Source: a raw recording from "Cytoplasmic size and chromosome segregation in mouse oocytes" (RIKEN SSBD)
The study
The authors artificially decrease or enlarge the cytoplasm of mouse oocytes, film controls alongside, and examine how cytoplasmic size relates to the spindle, the chromosomes and anaphase entry in meiosis I.

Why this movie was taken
It is one of many live recordings made to compare oocytes of different cytoplasmic size. Whether this oocyte is a control, halved or doubled was not recorded. Confocal, two panels. Left: fluorescence, a maximum projection of 11 planes 4 µm apart; green (EGFP) is probably spindle microtubules and magenta (mCherry) probably chromosomes, both inferred because the archive names no markers. Right: transmitted light, middle plane only. Field 53 µm, 0.119 µm per pixel. 161 frames, about 5.17 min apart, 0 to 826.9 min; the stage at the first frame is not recorded. Limits: 30 frames are missing and black; whole-field jumps are probably the microscope re-centring; images are smoothed, with gamma 0.8 and one fixed contrast per channel, so a weak channel can show mostly background; bleaching is uncorrected; depth is lost in the projection. The recording was not chosen for what it shows and may be uneventful.

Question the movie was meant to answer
How do the green and magenta signals and the cell change during the recording, when, and does the oocyte divide?

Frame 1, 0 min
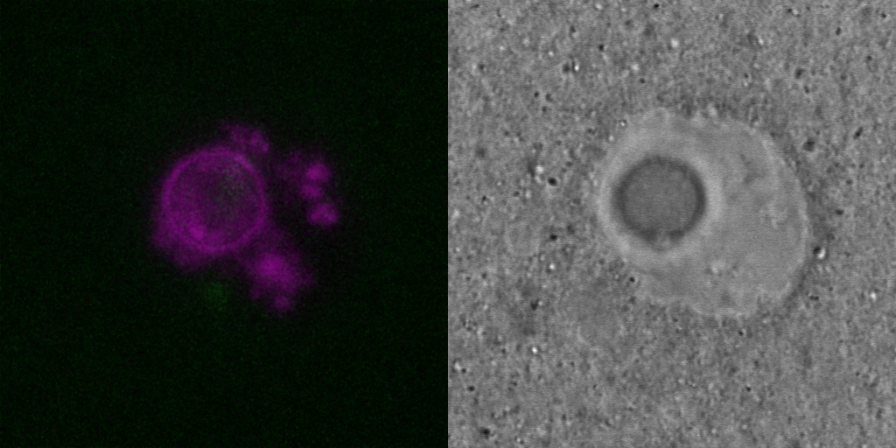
This is a fully grown mouse oocyte still in prophase I arrest, or only just leaving it, because its nucleus, the germinal vesicle, is intact. The nucleus shows as a smooth area about 25 µm across within granular cytoplasm, holding one dense nucleolus about 11 µm wide. The probable chromosome marker rims the nucleolus and labels several clumps beside it and elsewhere in the nucleus. This resembles the "surrounded nucleolus" arrangement, which in other work marks transcriptionally quiet oocytes competent to mature. The nuclear outline is slightly scalloped, perhaps an early sign of envelope breakdown, but one frame cannot show that.

The probable microtubule marker shows no spindle, only two faint patches, one near the nuclear edge and a larger one overlying the nucleolus in projection, possibly microtubule-organizing centres on the envelope. Mouse oocytes lack centrioles; after Cdk1 activation dissolves the envelope, many such centres and chromosome-driven nucleation normally build a spindle. It becomes bipolar over hours, aligns paired homologues and moves toward the cortex. Once the spindle checkpoint is satisfied, APC/C triggers separase and anaphase I, and a small polar body is extruded.

The study asks how cytoplasmic volume affects this, since more cytoplasm may enlarge the spindle and dilute checkpoint signals. The cytoplasm fills the field, so this oocyte's size cannot be judged here.

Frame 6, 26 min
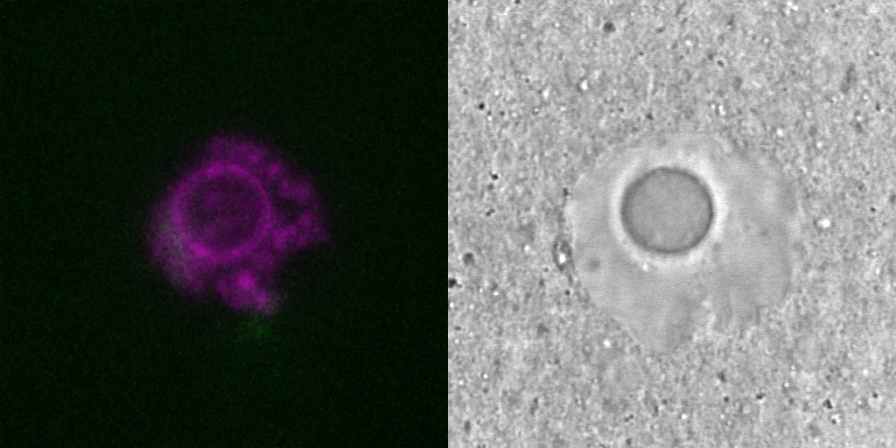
The oocyte is still in prophase I: its germinal vesicle still excludes the granular cytoplasm, and the nucleolus remains round and about 11 µm wide. In other work, the nucleolus disperses around envelope breakdown, so Cdk1 activity has probably not yet crossed that threshold. The nuclear edge smooths by 10–16 min, then becomes wavy and notched again, so the earlier scalloping was not steady progress toward breakdown. Cytoskeletal forces, known to make the oocyte envelope fluctuate, could explain this, though the new notch could also be early weakening.

The probable chromosome marker still rims the nucleolus, but the outlying clumps now form a more continuous cluster around it. Chromatin may be reorganizing or starting to condense; nuclear rotation seen in projection could look similar. The two probable microtubule patches persist: one stays faint below the lower chromatin, while the other, which lay over the nucleolus at 0–10 min, is now beside it. The shift of the second patch together with the chromatin pattern favours some nuclear rotation. These may be microtubule-organizing centres at the envelope, but there is no spindle.

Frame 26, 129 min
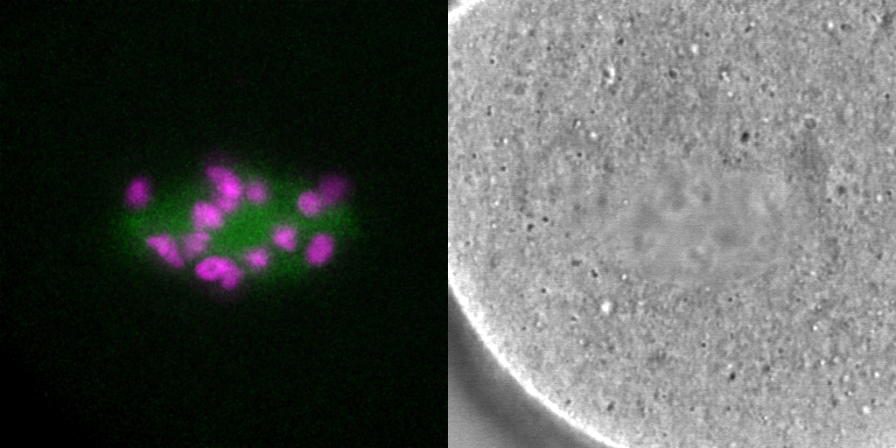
The oocyte has resumed meiosis: its germinal vesicle broke down between 83 and 93 min, and it is now in prometaphase I. At 83 min the envelope and nucleolus were still intact; by 93 min both were gone and the chromatin had collapsed into a brighter ring with trailing strands. Cdk1 activity has presumably crossed its threshold, driving nucleolar disassembly and condensation. The nuclear outline was smooth at 62–78 min, so the notch at 26 min was not the start of breakdown.

Microtubule signal rises among the chromatin by about 103 min, within 20 min of breakdown and before the chromosomes resolve into compact bodies, probably bivalents, by 114 min. Assembly therefore probably starts at or close to chromatin rather than waiting for separate chromosomes. Microtubules now form an elongated mass about 28 µm long that excludes cytoplasmic granules. About a dozen bodies, some probably overlapping bivalents, lie mostly around it, perhaps pushed outward along its surface. They are not aligned, and poles are not yet clear.

The visible cortex suggests a diameter near 75 µm, roughly normal, but this is a rough extrapolation.

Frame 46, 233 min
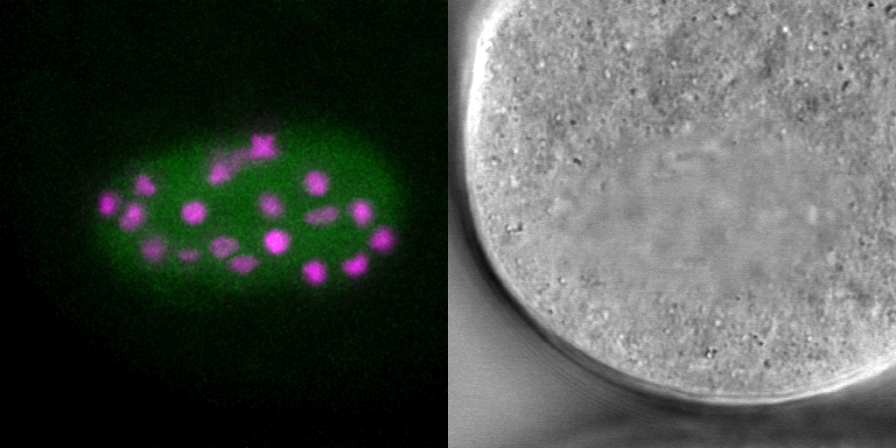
The oocyte remains in prometaphase I, having built a larger microtubule mass without aligning its chromosomes. The mass grows from about 28 to 36 µm long by 165 min, peaks near 39–40 µm at about 210 min, then shortens slightly to about 37 µm as it widens to about 20 µm. Its peak signal stops rising by about 145 min, but the signal and the granule-free area cover more of the cell, so total polymer has probably increased without becoming denser. Its ends stay broad and rounded, so microtubule-organizing centres have probably not yet focused into tight poles.

About 19 separate bodies are now countable, close to the mouse's 20 bivalents. Some look ring- or cross-shaped, fitting homologues still held by chiasmata. At 165–181 min many formed a slanted band between end groups, but by 217–233 min they lie along the whole mass. This could be failed congression, or spindle rotation seen in projection. Many attachments are probably still immature, with the checkpoint restraining APC/C. The visible cortex is smooth, with no anaphase or polar body.

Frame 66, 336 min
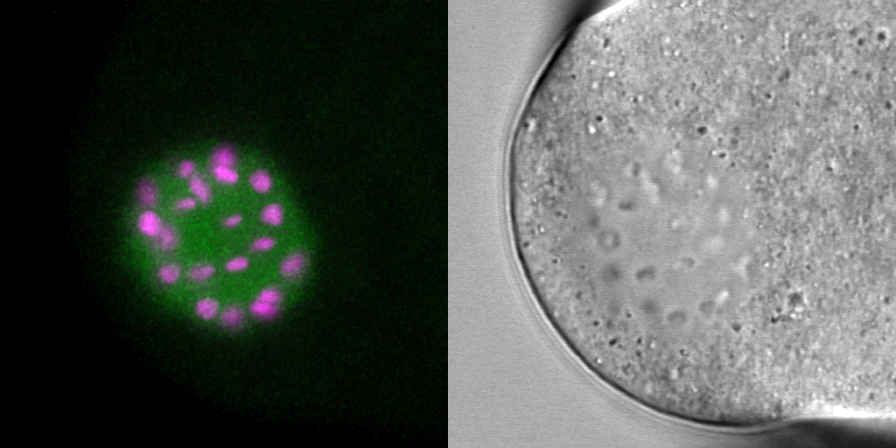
The oocyte is still in prometaphase I or approaching metaphase, and its spindle has probably tipped so that we now look along its long axis. The microtubule mass goes from about 37 µm long to a near-round 23–24 µm: it shortens gradually to about 31 µm by 284 min, then drops to about 25 µm by 300 min. Meanwhile its width rises slightly, from about 20 to 22 µm, and its signal strengthens a little. Real shortening may account for part of the slow phase, but the abrupt step without obvious polymer loss favours tipping.

By 300 min most bivalents encircle a microtubule-filled core, with more bodies inside the ring by 336 min. Many are visible together in the single transmitted-light plane, suggesting they have gathered near one level. In other work, mouse bivalents form such a prometaphase belt around the spindle before biorienting. No homologues separate and no polar body appears in view.

The cortex now bulges beside the spindle, between flatter flanks. No zona is visible around the cell, and some other oocytes in this dataset bulge near their spindles without a neighbour pressing on them, so a local cortical change is a likely cause; cytoplasmic movement could have turned the spindle. This outline makes my earlier 75 µm diameter estimate unreliable.

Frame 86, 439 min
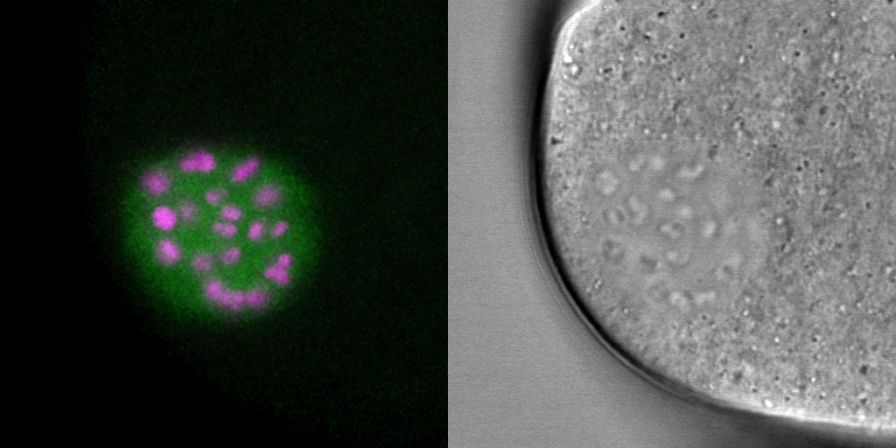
The oocyte stays in late prometaphase or metaphase I, and its bivalents are probably settling into a plate that we see nearly face-on. The bivalents begin as a fairly regular ring around a microtubule core, but by 424–439 min the ring is uneven and more of them occupy the middle. Most remain visible in the single transmitted-light plane, which fits a shallow disc, as in other mouse oocytes where a prometaphase belt converts to a filled plate. A change in tilt could contribute: the microtubule mass shrinks to about 22 µm and is almost round at 367–388 min, then lengthens to 24–25 µm from 398 min and stays slightly elongated.

About 20 bodies remain, with no separation into two sets. Roughly 350 min after envelope breakdown, this is not unusually late for mouse meiosis I, so APC/C is probably still restrained.

The gap between spindle and nearest cortex narrows from about 8 to 4 µm. This may be actin-driven migration, though the cortex also flattens there.

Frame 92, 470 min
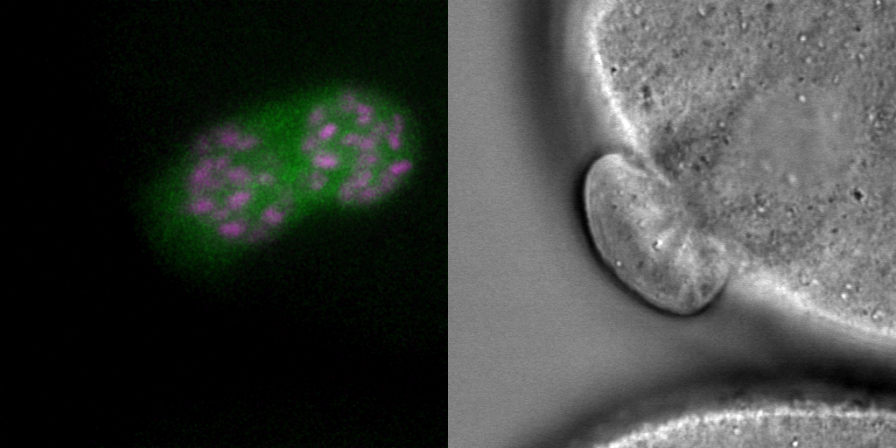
The oocyte enters anaphase I between 460 and 465 min, roughly 365–380 min after envelope breakdown, so the checkpoint has presumably been satisfied and APC/C has activated separase. About 20 bivalents persist through 460 min; at 465 min many more, smaller bodies fill the same disc, as expected if arm cohesion has been cut and homologues are parting mainly along our line of sight. This supports the face-on plate.

By 470 min two chromosome sets lie about 15 µm apart in projection, with microtubules between them narrowing slightly at a waist, probably a central spindle. The spindle has probably tilted back toward the image plane, so the apparent speed partly reflects turning.

The cortex now pushes out a lobe about 22 by 11 µm. One set lies at its base rather than inside it, while the other lies deeper, in the oocyte's granule-free region. In mouse meiosis I, cortical protrusion begins during anaphase (PMC6168559), so this is probably part of that response, but the lobe does not lie squarely at a spindle pole and may not be the final polar body. No clear lagging chromosome appears, though overlap could hide one.

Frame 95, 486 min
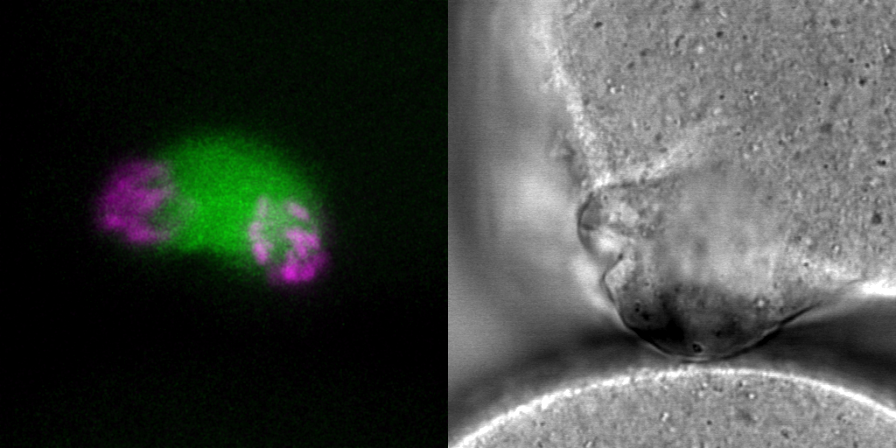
The oocyte is in late anaphase I, with its chromosome sets held at opposite ends of a dense central spindle and no completed cut between them. The sets move from about 15 to 18 µm apart by 475 min, then hold that spacing while each compacts. Microtubule signal leaves the poles and strengthens between the sets, as expected if kinetochore fibres shorten while antiparallel midzone microtubules bundle. The midzone becomes broad and bowed rather than pinched, so the slight waist at 470 min was not an advancing furrow.

The first lobe seems to shrink, although the set beside it now extends beyond the focused cell outline, so part of that protrusion probably lies at another depth. A second bulge, about 26 µm wide by 486 min, forms near the other set. Known Ran-GTP signalling from chromatin could be remodelling cortical actin near each set if the spindle lies nearly parallel to the cortex. In mouse meiosis II, two actin-rich bulges arise this way over a parallel spindle; one becomes the polar body and the other retracts (PMC8448345). Cell rolling or a contractile bleb could also explain the second bulge.

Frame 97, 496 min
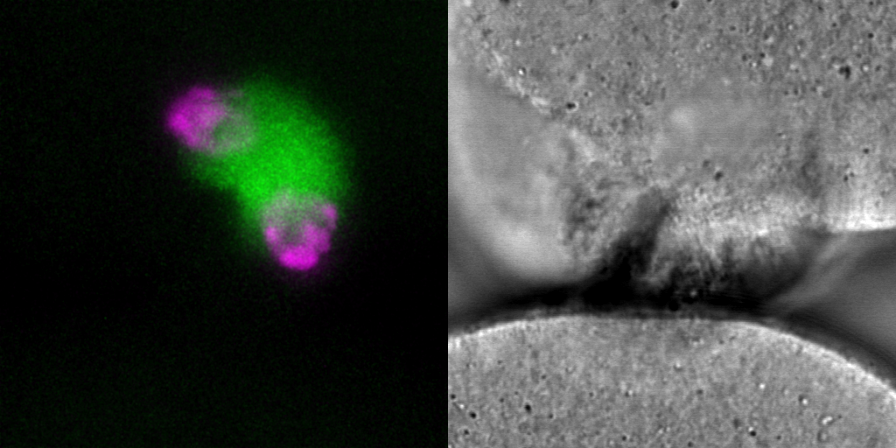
The oocyte is still in late anaphase I, but its spindle has swung round and cytokinesis may be starting from one side. The chromosome sets stay about 17–18 µm apart, so elongation has stalled, while their shared axis turns by roughly 35° in projection. The set that lay beside the first lobe now overlies oocyte cytoplasm, and the other lies nearer the second bulge, making that bulge the likelier polar body.

A dark cleft now runs inward between the lobes toward a notch on the concave side of the central spindle. This could be an actomyosin furrow directed by midzone signals, but the blurred outline also permits a fold between lobes. In other mouse meiosis I oocytes, spindles lying close and oblique to the cortex furrow only on the near side (PMC6168559), which fits. The midzone remains broad, so no cut is complete. In mouse meiosis II, furrow ingression together with attraction of chromatin to the cortex rotates a parallel spindle (PMC8448345); something similar, or cell rolling, could explain the turn. Each set is tightening into a cup whose hollow faces the midzone.

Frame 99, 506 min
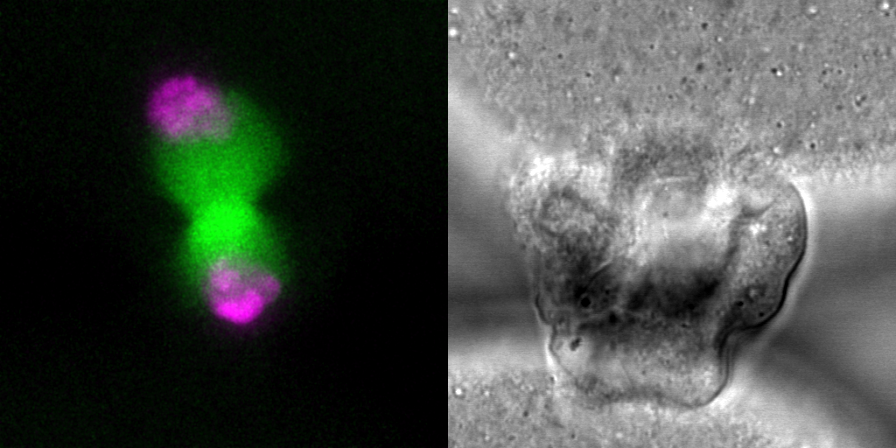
The oocyte is now dividing asymmetrically: a furrow is squeezing the central spindle while one chromosome set is carried into a growing polar body. The sets part from about 17 to 22 µm between 496 and 501 min, then nearly hold that distance as their axis keeps turning to lie more perpendicular to the oocyte surface. Anaphase B sliding probably contributes, but tilt into the image plane could explain part of so quick a jump.

Constriction was one-sided at 496 min; both flanks now indent to a waist about 7–8 µm wide. Microtubule signal concentrates beside it, on the polar-body side, as expected if RhoA-driven actomyosin is packing antiparallel midzone bundles. Microtubules still cross the waist, so cytokinesis is incomplete.

The set now inside the lobed protrusion is the one that lay away from the first lobe, so the second bulge, not the first, has become the polar body. The protrusion, roughly 30 µm wide, overlaps the neighbouring cell with no zona visible between them. Its irregular outline suggests strong cortical contractility and blebbing.

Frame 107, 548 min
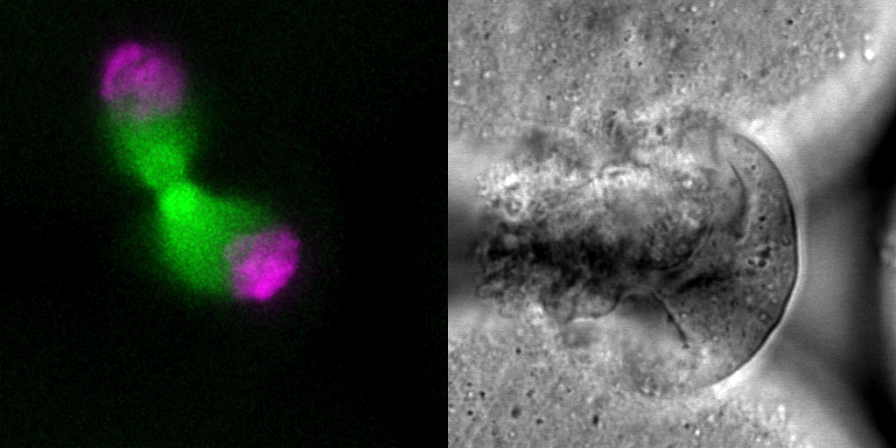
The oocyte is in telophase I, with its furrow closing the spindle's middle into a thin bridge. The waist narrows gradually to about 4 µm, and bright microtubule cones now taper towards it from both sides, although the polar-body side stays brighter. The actomyosin ring is probably compacting antiparallel bundles into a midbody. Signal still crosses the neck, so the oocyte and polar body remain joined.

The chromosome sets stay about 21–22 µm apart through 537 min, then reach about 24 µm at 543 and 27 µm at 548 min. The bridge bends progressively at the waist, from almost straight at 512 min to about 30° at 548 min, so the polar body is probably rolling or being pulled about a flexible joint. Bending alone would bring the sets closer, so the bridge itself must also be lengthening, through midzone sliding, pulling by the moving polar body, or tilt into the image plane. The oocyte's chromosome set dims slightly and rounds up, perhaps beginning to loosen, while the polar-body set changes little.

The polar-body cortex repeatedly folds and rounds up, still sharply indented at 543 min but a smooth dome about 30 µm across at 548 min. This suggests fluctuating contractility and blebbing, not steady growth.

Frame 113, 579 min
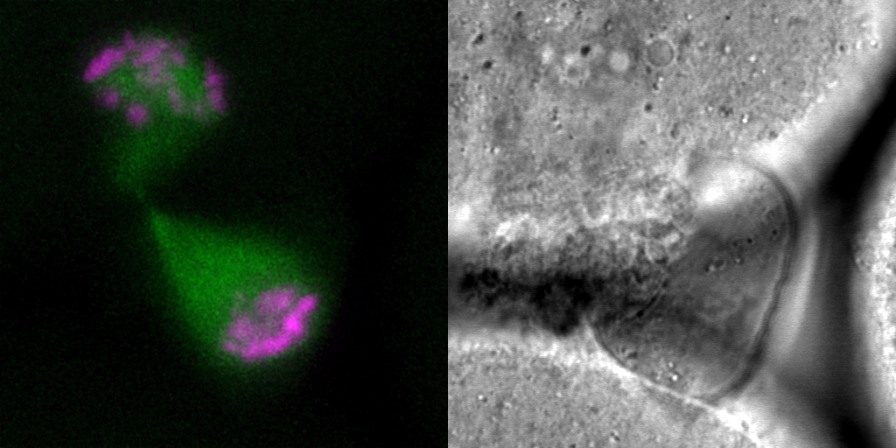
The oocyte is passing from telophase I towards meiosis II without any visible nucleus re-forming, while its link to the polar body thins to a thread. Its chromosome mass starts to open by 558–563 min and by 579 min is a loose, roughly 17 µm-wide field of separate bodies, probably paired sister chromatids (dyads). Microtubule signal fades from the oocyte side of the bridge and appears among them, as expected if reactivated Cdk1 and chromatin-driven nucleation are starting a new spindle. This supports true loosening after 548 min, though turning may add some spread.

The polar body keeps its chromosomes more compact and a broad, dimming microtubule cone, perhaps because the narrow neck limits exchange and its small cytoplasm differs. A small gap in microtubule signal at the neck by 563 min fits a maturing midbody, but a faint thread persists at 579 min, so abscission is unproven. The sets draw apart from about 27 to 33 µm even as the bridge bends further, to about 45–55°, so the link is still being stretched or turned into the image plane. The polar-body cortex ends smoother after further folding.

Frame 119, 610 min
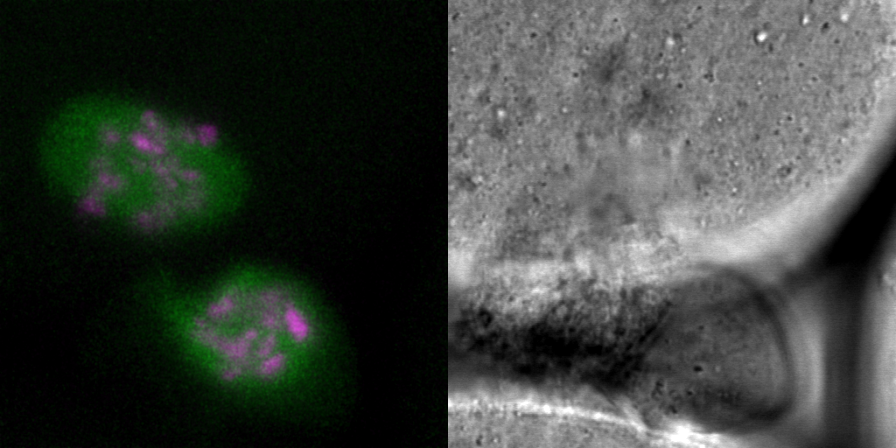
The oocyte is building its meiosis II spindle without an interphase and is probably in prometaphase II. By 594 min, microtubules around its loosened chromosomes form an ellipsoid about 25 by 15 µm, and that size is held at 610 min. Such speed fits high Cdk1 activity with nucleation near chromatin. The dyads remain scattered through it, somewhat more central by 610 min but with no plate. Its long axis lies roughly along the nearby surface, as in other mouse oocytes.

The oocyte's side of the old bridge has lost its microtubules by 594 min, and by 610 min only a faint tail remains on the polar body. The midzone has largely disassembled, though membrane abscission is unproven. The sets come back from about 34 µm apart at 584 min to about 25 µm at 594 and 610 min, probably because the polar body rolls or is released from the stretched bridge.

The polar-body chromosomes also open, from a crescent at 594 min to separate bodies in a microtubule haze. So their earlier compactness may have been only a delay, although a face-on turn contributes. Its cortex folds deeply at 594 min, then smooths.

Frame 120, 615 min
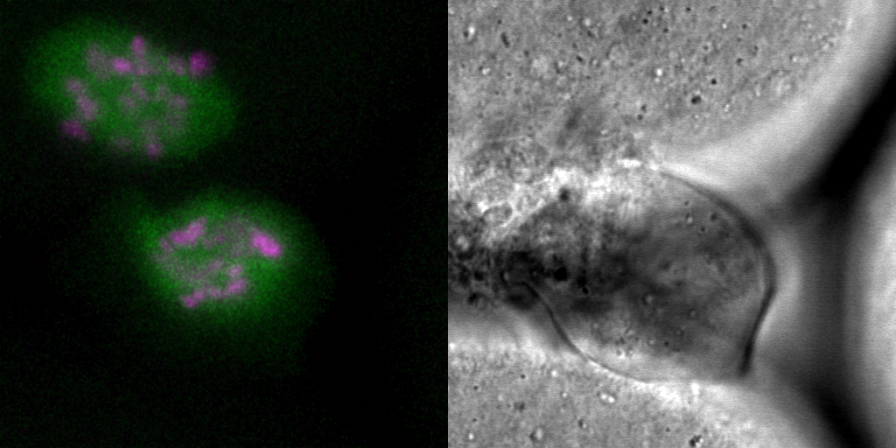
The oocyte remains in prometaphase II, with no plate formed. Its microtubule ellipsoid stays about 25 by 15 µm and the dyads are still spread through it, some at the surface. Spindle growth therefore seems to have paused while attachments are probably still being sorted.

The polar-body chromosomes now sit mostly in three peripheral groups around a sparser, microtubule-filled centre. They may be pushed outward as spindle-like microtubules assemble, but a slight roll could give the same view. The microtubule tail toward the oocyte is fainter still, fitting continued midzone loss. The two sets stay about 24 µm apart while the whole field jumps.

The transmitted-light plane has probably shifted too, because the polar-body edge sharpens abruptly and the clear zone over the oocyte spindle is lost. The polar body is about 32 by 25 µm here, with a pointed corner against the neighbouring cell, so it is large and probably still deformable. Its membrane curves inward toward the neck, but abscission is unresolved.

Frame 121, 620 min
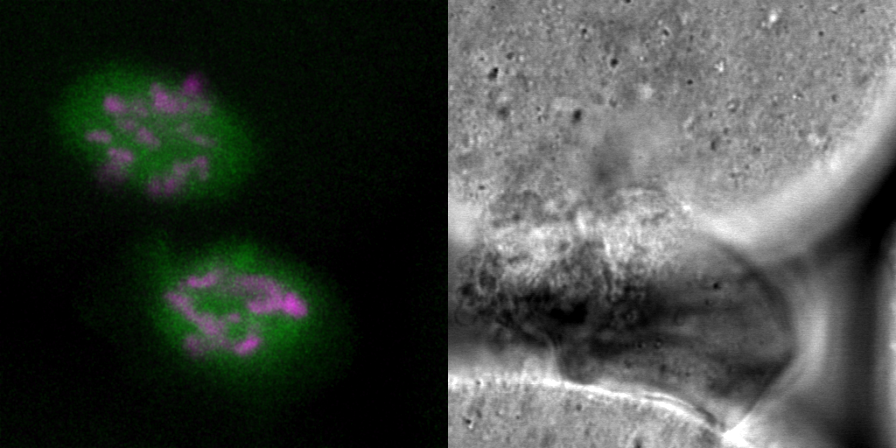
The oocyte remains in prometaphase II. Its microtubule ellipsoid stays about 24 by 15 µm with no focused poles, and its dyads show as distinct short rods scattered through it without a plate. The pause in spindle growth therefore continues, probably while kinetochore attachments are still being made and corrected.

In the polar body, the three chromosome groups now look joined into an almost continuous irregular ring, about 17 by 11 µm, with a few bodies inside. Spindle-like microtubules may be pushing chromosomes outward, as in a prometaphase belt, though a slight roll could also join the groups in projection. Condensed chromosomes in a microtubule haze suggest its cytoplasm is still M-phase-like.

The sets stay about 24 µm apart. A faint microtubule tail still points from the polar body toward the oocyte, so midzone loss is slow and abscission unproven.

A smoother, granule-poor patch reappears over the oocyte spindle as focus changes, supporting a focal shift at 615 min; the polar body's apparent flattening may be the same effect.

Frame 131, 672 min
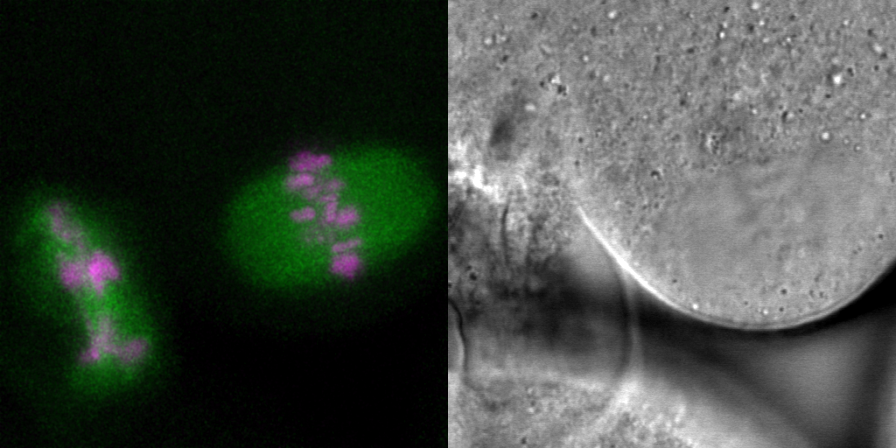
The oocyte brings its dyads into a plate and reaches metaphase II. Kinetochore attachments and chromosome-arm motors have probably drawn them to the spindle equator: scattered at 620 min, they form a loose band by 631–636 min and a tight plate by about 651 min, which then holds at roughly 14–16 µm long and 6 µm thick to 672 min. Spindle size hardly changes, at about 26 by 16 µm with broad, rounded ends, so the growth pause was not a stall in assembly. Its granule-free zone is now in focus about 4 µm from the cortex, with the axis roughly parallel to the surface. In other mouse oocytes, Emi2 restrains APC/C and holds this state.

The polar-body chromosomes narrow from a ring to three clumps strung over about 19–20 µm by 656–672 min, along a microtubule mass that lengthens from about 22 to 27 µm. This could be a belt rolled edge-on or a genuine collapse; no clear bipolar plate forms.

The microtubule tail is undetectable from 631 min, consistent with completed midzone loss. The sets stay near 21–22 µm apart until 656 min, then reach 29 µm, probably as the polar body shifts around the oocyte. Abscission remains unproven.

